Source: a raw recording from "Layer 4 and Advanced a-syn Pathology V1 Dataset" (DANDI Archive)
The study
Alpha-synuclein preformed fibrils, which seed Lewy-like aggregates, were injected into mouse primary visual cortex (V1), and neuronal calcium was later imaged there in vivo. Layer 4 was followed in Scnn1a-Cre:GCaMP8s mice at 3-6 months; Thy1-jRGECO1a mice were used at a later stage.

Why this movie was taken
It is one of many runs collected to follow V1 activity after injection. It shows live mouse 1159, 5 months after injection; the file does not say whether it got fibrils or was a control. The run is labelled DG, read as drifting gratings; stimulus times are not stored. Two-photon imaging of GCaMP8s, targeted mainly to layer 4 excitatory neurons, which brightens when they fire and does not label aggregates. Left: fluorescence, fixed contrast. Right: same field, rise above each pixel's 30th percentile in this clip, black 0% to white +63%; fine speckle is noise, embossed edges are tissue motion. The clip is a 59.6 s excerpt (raw frames 128-727 of 1500, 10 per second), four averaged per frame, 0.4 s apart, so fast events are blurred. Frames were rigidly aligned (largest shift 2 px) and smoothed; bleaching is not corrected. Scale not recorded; the picture may be rotated or mirrored.

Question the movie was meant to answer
Which cells in this field change in calcium signal during the visual stimulation run, when, and are any changes shared between cells?

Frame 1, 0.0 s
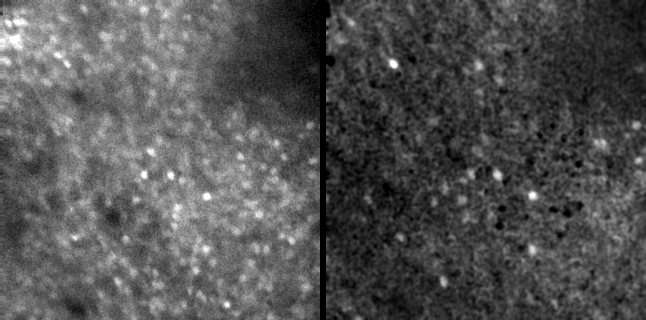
The tissue is a sheet of mouse V1, mostly layer 4 excitatory neurons packed as small round somata in a haze of labelled dendrites and axons. Layer 4 is the main cortical target of visual thalamic input, which it passes on within the local circuit. When a neuron spikes, calcium enters through voltage-gated channels, binds GCaMP8s and raises fluorescence, which fades as calcium is cleared. In V1 generally, each grating drives only the cells tuned to its direction and retinal position, so sparse, changing subsets are expected. The experiment asks whether that activity is altered after fibril injection, but this animal's treatment is unknown and aggregates are invisible here.

At this moment somatic activity is sparse, but the neuropil is broadly raised. Roughly ten scattered somata stand well above their own baselines, including a strong one near the centre and another in the upper left. The field as a whole sits about 14% above its baseline, which could be shared dendritic and axonal activity or simply brighter imaging. Dark cell-sized spots, clustered among the right-central neurons, lie on bright resting somata and are probably cells slightly out of the focal plane, so they should not be read as silent. Resting brightness alone reflects expression and focus as well as calcium. The dim corner with few visible cells is probably shadowed by a surface vessel. One frame cannot tell whether the active cells share a drive.

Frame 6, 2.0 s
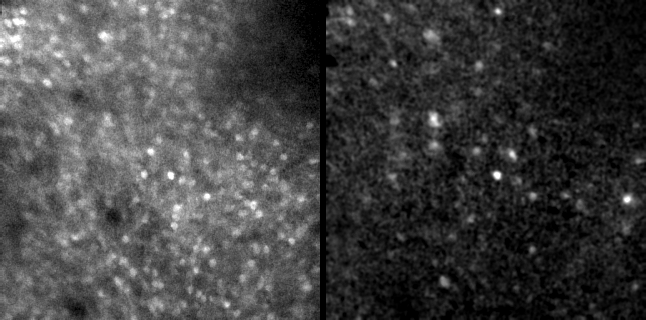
The network swaps much of its active subset within two seconds: some neurons' calcium transients decay while others begin firing. The strong central cell fades by 1.2 s, then partly rebounds at 2.0 s, while the upper-left cell fades more gradually, as calcium is cleared and probably few new spikes arrive. A neighbour of the central cell, already active at 0.0 s, strengthens from 0.8 s and stays high, suggesting continued spiking. Another cell beside it and one near the right edge are clearly active by 1.2 s. A vertically aligned pair to the left of centre follows in sequence, the lower first, the upper strongest at 2.0 s. These staggered onsets argue against one simultaneous drive to all of them; different tuning, or spontaneous activity, could produce the turnover.

The right-hand neuropil is diffusely raised through 0.8 s, with a streak near the edge cell, then subsides. This could be shared input. The right-hand somata regain their normal contrast over the same 1-2 s, so the tissue is also settling into its usual focal plane, and some apparent onsets here may partly reflect that.

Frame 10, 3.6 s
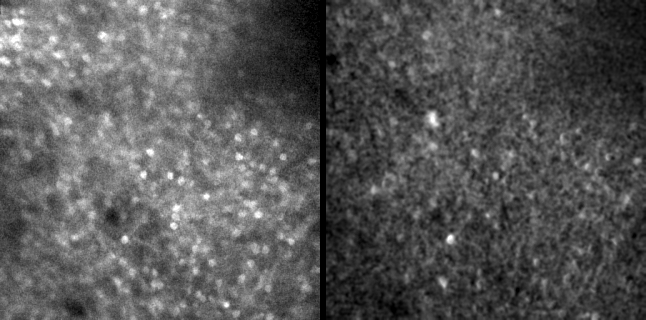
Most of the active subset is now winding down, while a diffuse signal rises across the tissue. The bright neighbour of the first central cell dims stepwise from 2.0 to 3.6 s, and the right-edge cell falls over about the same period. In other work, GCaMP8s signals from brief firing decay within roughly a second, so a few late spikes probably stretch the neighbour's decline. The upper cell of the vertical pair stays high throughout, suggesting continued firing, whereas its lower partner stays weak. A cell below centre is weak at 2.8-3.2 s, then becomes clearly active at 3.6 s, again out of step with the others.

The neuropil is still low at 3.2 s, then jumps by about 10% field-wide at 3.6 s. This could be shared axonal and dendritic activity, perhaps from a new stimulus or a change in arousal. The tissue slid sideways by less than a pixel between these frames, which explains the embossed soma edges but not a field-wide rise, and the cells stay equally sharp, so a focal shift is an unlikely cause. Because the shadowed corner rises too, a change in overall brightness remains possible.

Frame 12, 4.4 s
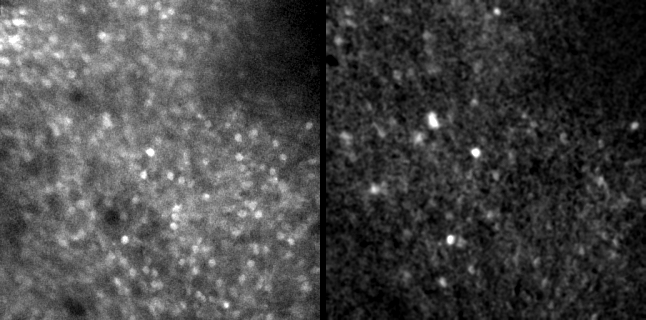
A new sparse subset of neurons is now recruited as the diffuse signal peaks and collapses. A neuron near the centre climbs steeply from a weak rise at 3.6 s, through 4.0 s, to one of the strongest signals at 4.4 s, most likely a burst of spikes adding calcium faster than it is cleared. A cell on the left rises over the same 0.8 s. Two others, one just below and left of the persistent upper pair cell and one near the right edge just below the shadowed corner, become distinct only at 4.4 s; this right-edge cell was also briefly bright at 0.8 s. Such near-coincident onsets could reflect a shared drive, perhaps a grating these cells prefer, but one instance could be chance. The upper pair cell and the cell below centre stay high, so sustained firing overlaps the new recruitment.

The neuropil peaks at 4.0 s, about 13% above its level at 3.2 s, then drops by about 10% field-wide at 4.4 s while these somata brighten. The cells are no sharper after the fall than before it, so refocusing does not explain it. A brief wave of shared neuropil activity or a change in overall brightness fits better.

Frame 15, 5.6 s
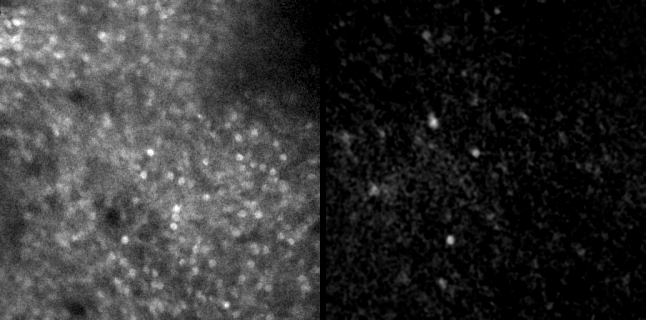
The active subset is winding down without comparable replacements, each neuron on its own time course. The recently recruited central cell weakens from 4.8 s but keeps about two thirds of its local signal to 5.6 s, too long for one brief burst, so it probably continues to spike. The small cell beside the upper pair cell falls by half at 4.8 s and the right-edge cell is nearly gone by 5.2 s, whereas the left cell dips and partly recovers at 5.2 s. The upper pair cell declines only slightly, while the cell below centre holds until 5.2 s before weakening. These unequal declines offer little support for a sustained drive shared by the cells that appeared together at 4.4 s.

A small right-hand group brightens only at 4.8 s, too briefly to separate firing from motion. The neuropil then falls by about 6% field-wide at 5.6 s. Reduced shared input or arousal could contribute, but even the shadowed corner darkens, so an overall brightness change may explain part of it and exaggerate the somatic declines.

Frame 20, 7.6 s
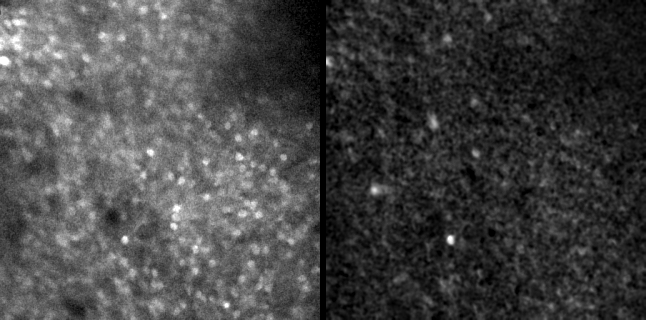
The activity has narrowed to a few neurons that keep firing or resume firing, so the winding down at 5.6 s was a partial lull, not the end of this subset's activity. The cell below centre recovers from 6.0 s, is strong by 6.4 s and stays high to 7.6 s. The left cell also strengthens over 6.0-6.8 s and persists. GCaMP8s would be expected to fade well within this time after a brief burst, so both cells probably keep spiking. Their overlapping recovery could reflect shared input, but the upper pair cell and central cell instead hold and then weaken by 7.6 s.

A neuron at the far left edge brightens abruptly at 7.6 s, probably a new burst, though movement at the border could contribute. The neuropil rises diffusely from 7.2 to 7.6 s, especially on the right, without matching somatic recruitment. Weak shared input or arousal is possible, but the shadowed corner lifts slightly too, so part of it is probably a general brightness change.

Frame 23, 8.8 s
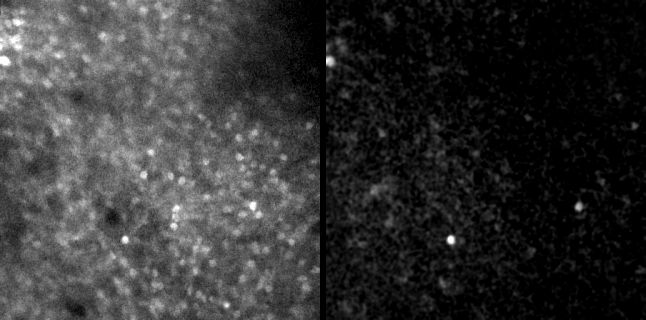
A brief burst recruits a neuron in the right-hand cluster while one cell sustains its activity and most of the older subset falls silent. The cluster neuron has only a diffuse rise around it at 8.0 s, peaks sharply at 8.4 s and has partly decayed by 8.8 s, as expected if a short spike burst ends and calcium clears. A nearby cell is also clearest at 8.4 s, and so is the right-edge cell, which flashed at 0.8 and 4.4 s as well. Peaks spaced about 4 s apart suggest that a repeating drive, perhaps the stimulus cycle, reaches this cell.

The cell below centre stays strong throughout, so it probably keeps firing. The left and upper pair cells fade by 8.4 s, before the main field-wide drop. The far-left cell dips and recovers by 8.8 s, which makes real activity likelier, though it still lies at the border.

The neuropil peaks at 8.0 s, 4 s after its previous peak, then falls steeply by 8.8 s, in the shadowed corner too. The spacing favours shared, possibly visually driven input, but a brightness change cannot be excluded and may exaggerate the right-hand decays.

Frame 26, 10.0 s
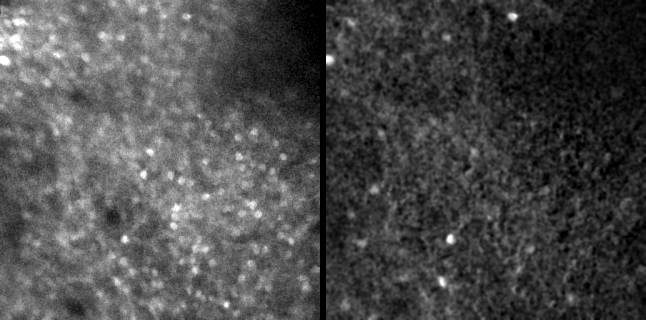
Two more neurons join the active subset while one keeps firing and the right-hand cluster cell falls silent. The cluster cell's calcium signal has halved by 9.2 s and is nearly lost in the background by 9.6 s, even as the surrounding neuropil rises. This supports a brief burst that truly ended, rather than a decay created by the earlier field-wide drop.

The cell below centre stays strong, now for more than three seconds, so repeated spiking is likely; its raw signal looks slightly weaker at 10.0 s. A neuron near the top appears faintly at 9.6 s and strongly at 10.0 s, probably as a burst builds. A second, just below the sustained cell, is weakly raised throughout, then brightens sharply at 10.0 s. Shared input could align these distant cells, but embossed edges at 10.0 s show movement, which may exaggerate the second cell's jump and the far-left cell's recovery. The gradual neuropil rise is similarly ambiguous: weak shared activity, or returning brightness.

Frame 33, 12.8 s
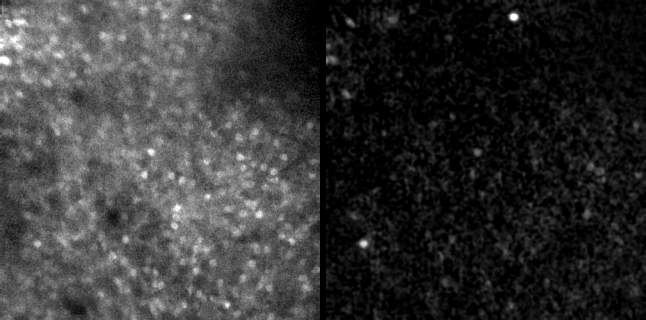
The network hands activity from the long-active cell below centre to other neurons. That cell stays strong to 10.4 s, drops by 10.8 s and is lost by 12.8 s; its lower neighbour fades more gradually. Both are probably firing less as calcium clears. The steepest drop comes as other somata brighten, so a general loss of light cannot explain it alone.

The central neuron recruited at 4.4 s climbs to a renewed peak around 10.8 s and two upper-left neurons brighten over the same period, whereas the vertical pair to its left stays quiet. A cell just below the central neuron rises weakly, and two cells right of centre are clearest at 11.2-11.6 s. Partly overlapping drive is possible, but their onsets and durations differ. A lower-left neuron becomes clear at 12.0 s and is strongest at 12.4 s, probably a separate burst.

The top neuron stays strong throughout, so repeated spiking is likely. The neuropil rises again at 12.0 s, 4 s after its last strong peak, and the right-edge cell shows a weak blip at 12.4 s, which fits the same repeating drive. The field then falls by 12.8 s; a brightness change may exaggerate the late fading, so this is not clear evidence of network silencing.

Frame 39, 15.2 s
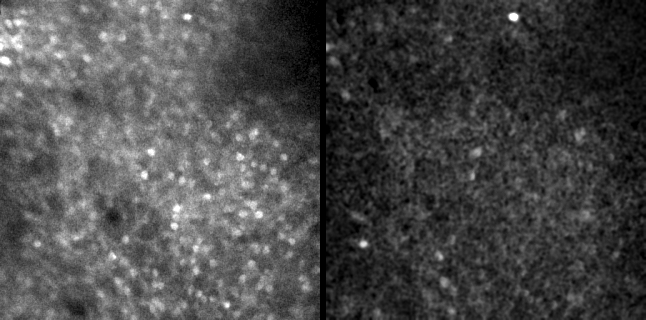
The network stays sparsely active, with one neuron still firing and a few weaker ones joining. The top neuron has now been bright for about five seconds, far longer than a brief GCaMP8s transient should last, so it probably keeps spiking. The lower-left neuron fades from 12.8 to 14.4 s as calcium clears, then rebounds at 15.2 s, probably with new spikes.

Two neighbours below and left of centre build gradually. The lower, the same cell that flared just below the sustained neuron at 10.0 s, is weak early and clear again by 14.4 s, while the upper emerges at 14.4 s and strengthens by 15.2 s. An upper-left neuron is clearest at 14.4-14.8 s, then weakens. The central neuron is nearly lost at 13.2 s but recovers, and the cell just below it joins only at 15.2 s, so these two neighbours are out of step.

The neuropil is low until 14.0 s, then rises at 14.4 s and more broadly at 15.2 s. Shared input or arousal is possible, but the shadowed corner lifts slightly too, so a brightness change may contribute, including to the late somatic gains.

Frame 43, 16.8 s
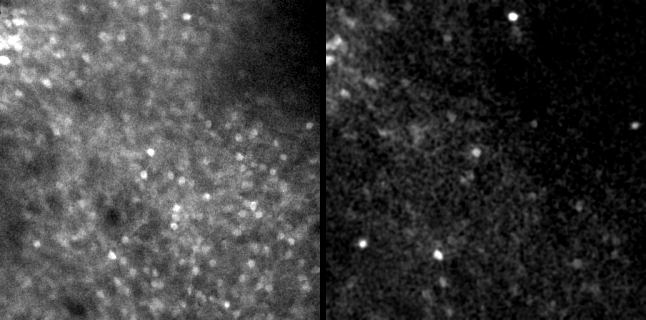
The network adds separate bursts to its ongoing activity while the top neuron keeps firing. The right-edge cell just below the shadowed corner appears at 16.0 s, peaks at 16.4 s and is weaker by 16.8 s, a short burst followed by calcium clearance. It has now peaked at 0.8, 4.4, 8.4, weakly at 12.4, and 16.4 s, a steady spacing of about 4 s that suggests it follows a repeating drive such as the stimulus cycle. A fainter cell in the same band also appears at 16.0 s, but its rise is too weak to establish shared drive.

The upper of the two neighbours below and left of centre nearly loses its earlier signal by 16.0 s, returns at 16.4 s and jumps at 16.8 s. This looks like a new burst rather than a continuation of the earlier build-up. The central neuron strengthens by 16.0 s and stays active while the cell just below it remains weaker. The lower-left neuron dips at 16.0-16.4 s, then recovers.

The neuropil peaks around 15.6 s, again near the 4 s spacing. At 16.8 s the right-hand neuropil and shadowed corner darken while several upper-left somata brighten. This opposition could reflect regional activity, but tissue tilt or uneven brightness is also possible, so I would not call it coordinated recruitment.

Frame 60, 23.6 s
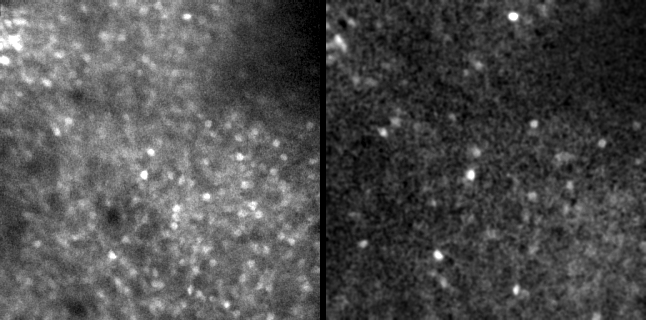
The network passes through a quieter stretch, then recruits a partly different subset. By 18.4-18.8 s the lower-left neuron and the upper of the two neighbours below and left of centre have weakened and the right-edge cell is gone, probably as bursts end and calcium clears; both of the first two are active again around 20 s. A right-hand cluster neuron, at the site that burst at 8.4 s, rises at 20.0 s, peaks at 20.4 s and is nearly gone by 21.6 s.

The two central neighbours now swap roles: the lower cell becomes very bright by 20.8-21.2 s and stays strong to 23.6 s, while the upper, the neuron recruited at 4.4 s, fades by 20.8 s. The lower cell holds while the whole field darkens at 21.2-21.6 s, so real, probably repeated firing is likely. The top neuron stays bright for about 13.6 s in all, suggesting tonic or repeated firing rather than one brief response.

At 23.6 s the upper of the lower-left neighbours is strong again and several neurons appear on the left, right and near the bottom. Shared drive is possible, but the neuropil and shadowed corner brighten too, so a brightness change may contribute.

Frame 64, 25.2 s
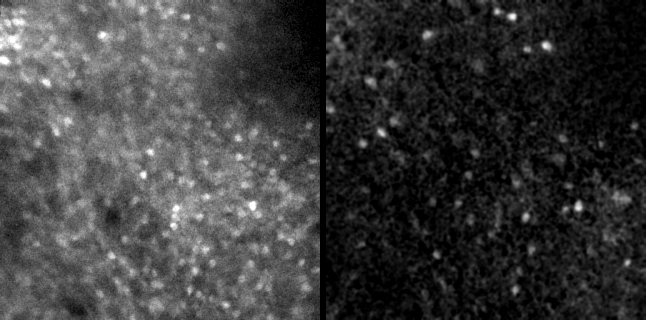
The network hands activity from one subset to another in staggered steps. The upper of the two neighbours below and left of centre loses nearly all its signal by 24.0 s while the neuropil is at a peak, and the lower central cell declines more gradually, to under half by 25.2 s. That suggests firing stopped or slowed and calcium cleared, although movement at 24.0 s may sharpen the first drop.

A neuron right of and below centre becomes clear at 24.4 s and stays active, and a left-hand neuron also starts at 24.4 s. A cell near the right edge peaks at 24.4 s and is almost gone by 25.2 s, probably a short burst. The right-hand cluster neuron that fired at 8.4 and 20.4 s jumps at 24.8 s and persists to 25.2 s as the background falls, which favours real spiking; these times again fall near multiples of 4 s apart. At 25.2 s, several cells near the top, including one beside the shadowed corner, brighten together in one of the largest joint recruitments so far. Shared input is plausible, but the right-hand cell pattern also changes slightly here, so a small change of focal plane could reveal neighbours at once. The top neuron stays bright and weakens only slightly at 25.2 s.

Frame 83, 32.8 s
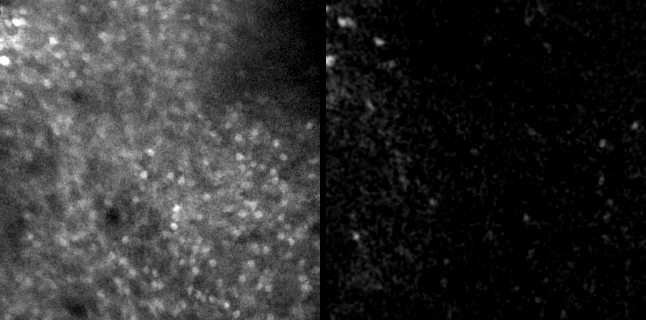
The network alternates between two partly separate subsets, and the one active at 25.2 s partly returns. The cell beside the shadowed corner is mostly silent by 26.4 s and the neuron right of and below centre by 27.2 s. A cell on the left strengthens instead and stays strong to 28.8 s, probably by repeated spiking. Its close neighbour declines from 26.0 s and is nearly lost by 28.8 s, while a cell farther toward the centre rises at 26.8 s and peaks at 28.4 s, so even this subset is staggered. The long-active cell below centre of 4-10 s also fires again, strongest at 28.0-28.4 s. These cells stand out while the neuropil darkens, which favours real firing.

By 30.0-30.4 s this subset has largely faded, and the cell beside the corner, the neuron right of and below centre and weaker cells beneath it light up again together. A shared drive such as a recurring grating could explain this, but so could tissue returning to the same focal plane. The right-edge cell flashes at 28.4 and 32.4 s, keeping its 4 s spacing.

An upper-left spot, perhaps two touching cells, is intense at 30.0-32.0 s and weaker at 32.8 s, when a far-left cell is bright. The right-hand fading then accompanies a field-wide drop that includes the shadowed corner, so a brightness change may exaggerate it.

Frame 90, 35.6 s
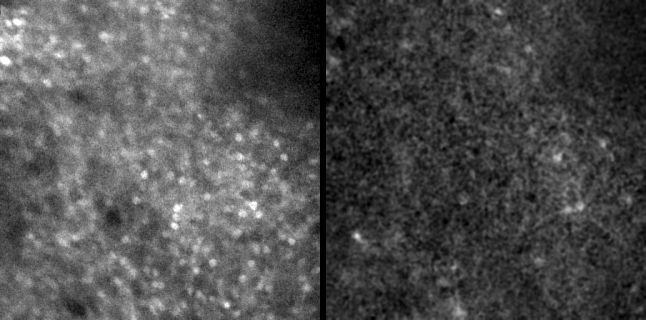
The network lets its upper-left subset fall silent and then recruits neurons in the right-hand cluster. The intense upper-left spot, its neighbour and the far-left cell stay active through 33.6 s, weaken together by 34.4 s and are nearly gone by 35.6 s. Their last fading happens as the neuropil rises, so less spiking and calcium clearance are likelier than loss of light. The shared decline could mean a common drive ended, but local tissue movement could also contribute.

A lower-left neuron, a close neighbour of the one active at 12-24 s, climbs to a peak at 33.6 s, fades by 34.8-35.2 s and rebounds at 35.6 s, probably two bouts of firing. A top cell flares at 34.0-34.4 s and quickly weakens, as expected of a short burst.

The neuropil rises from 34.8 s, first on the right, then by about 10% field-wide at 35.6 s, 4 s after its previous peak at 31.6 s. At 35.6 s a right-hand cluster neuron and an adjacent pair below it stand out above this rise, so real firing, perhaps from shared visual input, is plausible. The shadowed corner lifts too, so a brightness change may add to it; the cells stay equally sharp, which argues against focus.

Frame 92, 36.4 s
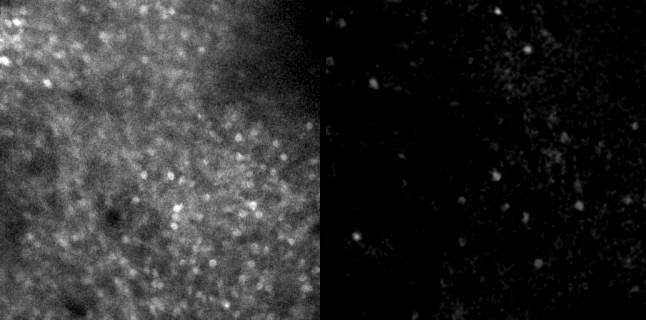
The network recruits a scattered new subset as most of the right-hand cluster activity fades. A neuron near the centre, the one active around 2 s, brightens by 36.0 s together with an upper-left neuron and a cell near the shadowed corner that neighbours the one active at 25.2 and 30.4 s. They stay distinct at 36.4 s while the surrounding neuropil collapses, so new spikes are the likely cause, not a general gain in light. The right-edge cell also flashes at 36.0 s, on its 4 s spacing. Their similar timing at distant sites makes a shared visual drive likelier, though one coincidence cannot show it for the others.

The cluster neuron weakens by 36.0 s while the neuropil is still raised, as expected if a short burst ends and calcium clears. One cell of the adjacent pair also fades, but its partner persists, so even these touching neighbours do not fire as a unit. The lower-left neuron stays active, probably with continued spiking.

The neuropil drop at 36.4 s is abrupt, about 14%, and includes the shadowed corner. The cell pattern is as sharp as before, so this is reduced shared input, a brightness change or both, rather than a loss of focus.

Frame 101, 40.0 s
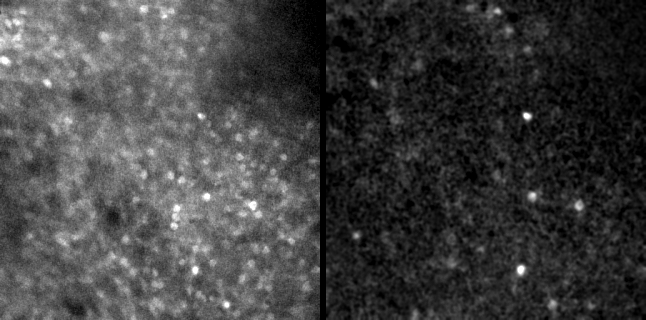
The network passes through a brief lull, then recruits a new subset cell by cell. The central neuron and the cell near the shadowed corner fade by 36.8 s and are nearly lost by 37.6 s, probably as calcium clears, though the dark field may exaggerate this.

A neuron at the lower edge of the shadowed corner emerges at 38.0 s, nearly doubles between 38.4 and 38.8 s and stays intense to 40.0 s. A cell well below centre follows, modest until 38.8 s and very bright from 39.2 s. A neuron just right of and below centre, the strong cell of 0.0 s, is clear at 39.2 s and peaks at 39.6 s. The first two stand out while the right-hand neuropil is dark, so spiking is more likely than a general gain in light. The staggered onsets do not suggest one synchronous drive; different tuning to a grating or spontaneous firing would fit.

A bottom cell peaks around 38.8 s and, like the lower-left neuron, weakens by 40.0 s despite rising neuropil, so both probably fire less. The neuropil lifts again at 40.0 s, about 4 s after its last peak, and the cluster-pair cell that had persisted at 36.4 s returns then, probably in a second bout.

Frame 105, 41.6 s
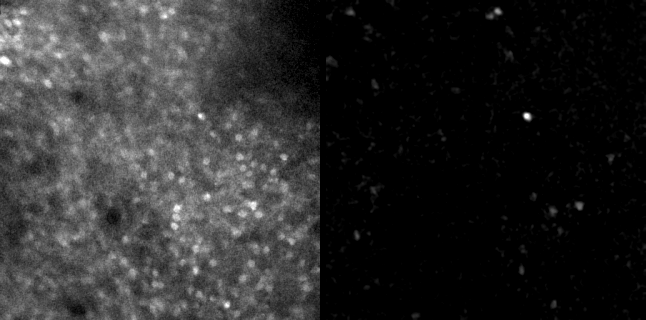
The network loses most of its recent subset cell by cell, while one neuron keeps firing. The cell at the lower edge of the shadowed corner stays intense through 41.6 s, nearly three seconds after its jump, which suggests repeated spiking.

The cell well below centre declines steadily from 40.0 s, and the neuron just right of and below centre weakens alongside it, probably as spiking slows and calcium clears. The cluster-pair cell instead peaks at 40.4 s, while those two are already falling, and is down to about half by 41.2 s, as expected of a short, separate burst. The offset timing argues against one drive ending for all three. The cell well below centre and the cluster-pair cell keep fading at 41.2 s although the neuropil lifts slightly, so loss of light alone cannot explain their decline.

At 41.6 s the neuropil falls by a further 5-7% across the field, the shadowed corner included. Reduced input or a brightness change could do this, and the weak spot newly visible beside the cluster-pair cell against the darker field is not secure evidence of firing.

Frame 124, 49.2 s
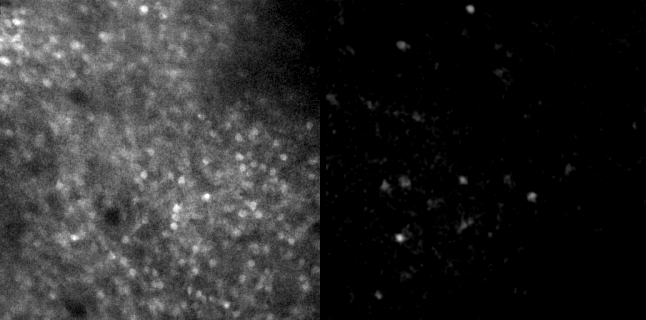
The network passes through a lull as its most persistent neuron stops firing, interrupted by a brief joint burst, then recruits a new scattered subset. The cell at the lower edge of the shadowed corner is intense through 44.0 s, more than five seconds after its jump, so it probably spiked repeatedly. It is weak by 45.6 s and almost lost by 48.0 s, even after the neuropil partly recovers at 47.2-47.6 s, which favours calcium clearance over loss of light.

An upper-left neuron emerges at 44.0 s and persists to 49.2 s, including through the darkest field at 46.8 s, so sustained firing is likely. A top cell rises at 43.6-44.0 s, weakens by 46.8 s and returns by 47.6 s, probably in two bouts. At 44.8 s, with a neuropil peak, about ten sites switch on together, including the cell beside the shadowed corner of 25.2 s, a right-edge neuron that peaked at 24.4 s and the first lower-left neuron; most fade by 46 s. Their shared timing, again near the 4 s spacing, suggests common drive, though the brighter field may help.

By 49.2 s a different lower-left neuron, a central cell, the neuron just right of and below centre and two left-hand neighbours stand out as the right-hand neuropil darkens. New spiking, perhaps under shared visual drive, is plausible.

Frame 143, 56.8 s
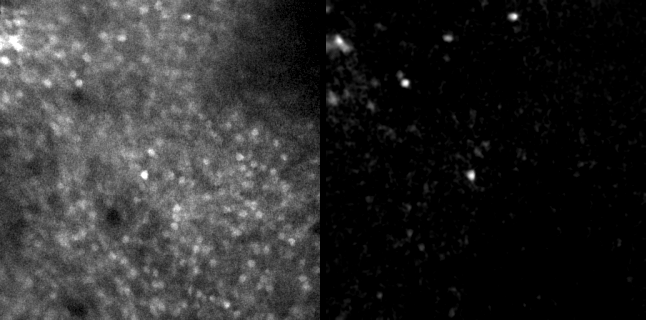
The network lets the subset seen at 49.2 s fade unevenly, then recruits a few strongly active neurons in steps. The lower-left neuron and the one just right of and below centre last to about 51.6-52 s, probably with continued spiking, while the two left-hand neighbours fade by 51.2 s. The lower of the two central neighbours, which fired at 21-23.6 s, is strong by 51.2 s and intense by 51.6 s. The top neuron that was active from 10 to 25 s follows by 52.8 s, and an upper-left neuron switches on at 54.4 s and is intense by 55.6 s. These offsets suggest separate drives or tuning rather than one synchronous input.

All three remain bright at 56.8 s although the neuropil has collapsed, so ongoing spiking is likelier than a general gain in light. The first two dip at 55.6 s and recover, which could mean two bouts of firing, but the raised neuropil at that moment reduces their contrast and may contribute. The upper-left neuron peaks then, so the dip is not network-wide.

Several far-left cells brighten by 52.8-54.4 s, and one persists to 56.8 s. Shared input is possible, but their smeared outlines suggest local tissue movement.

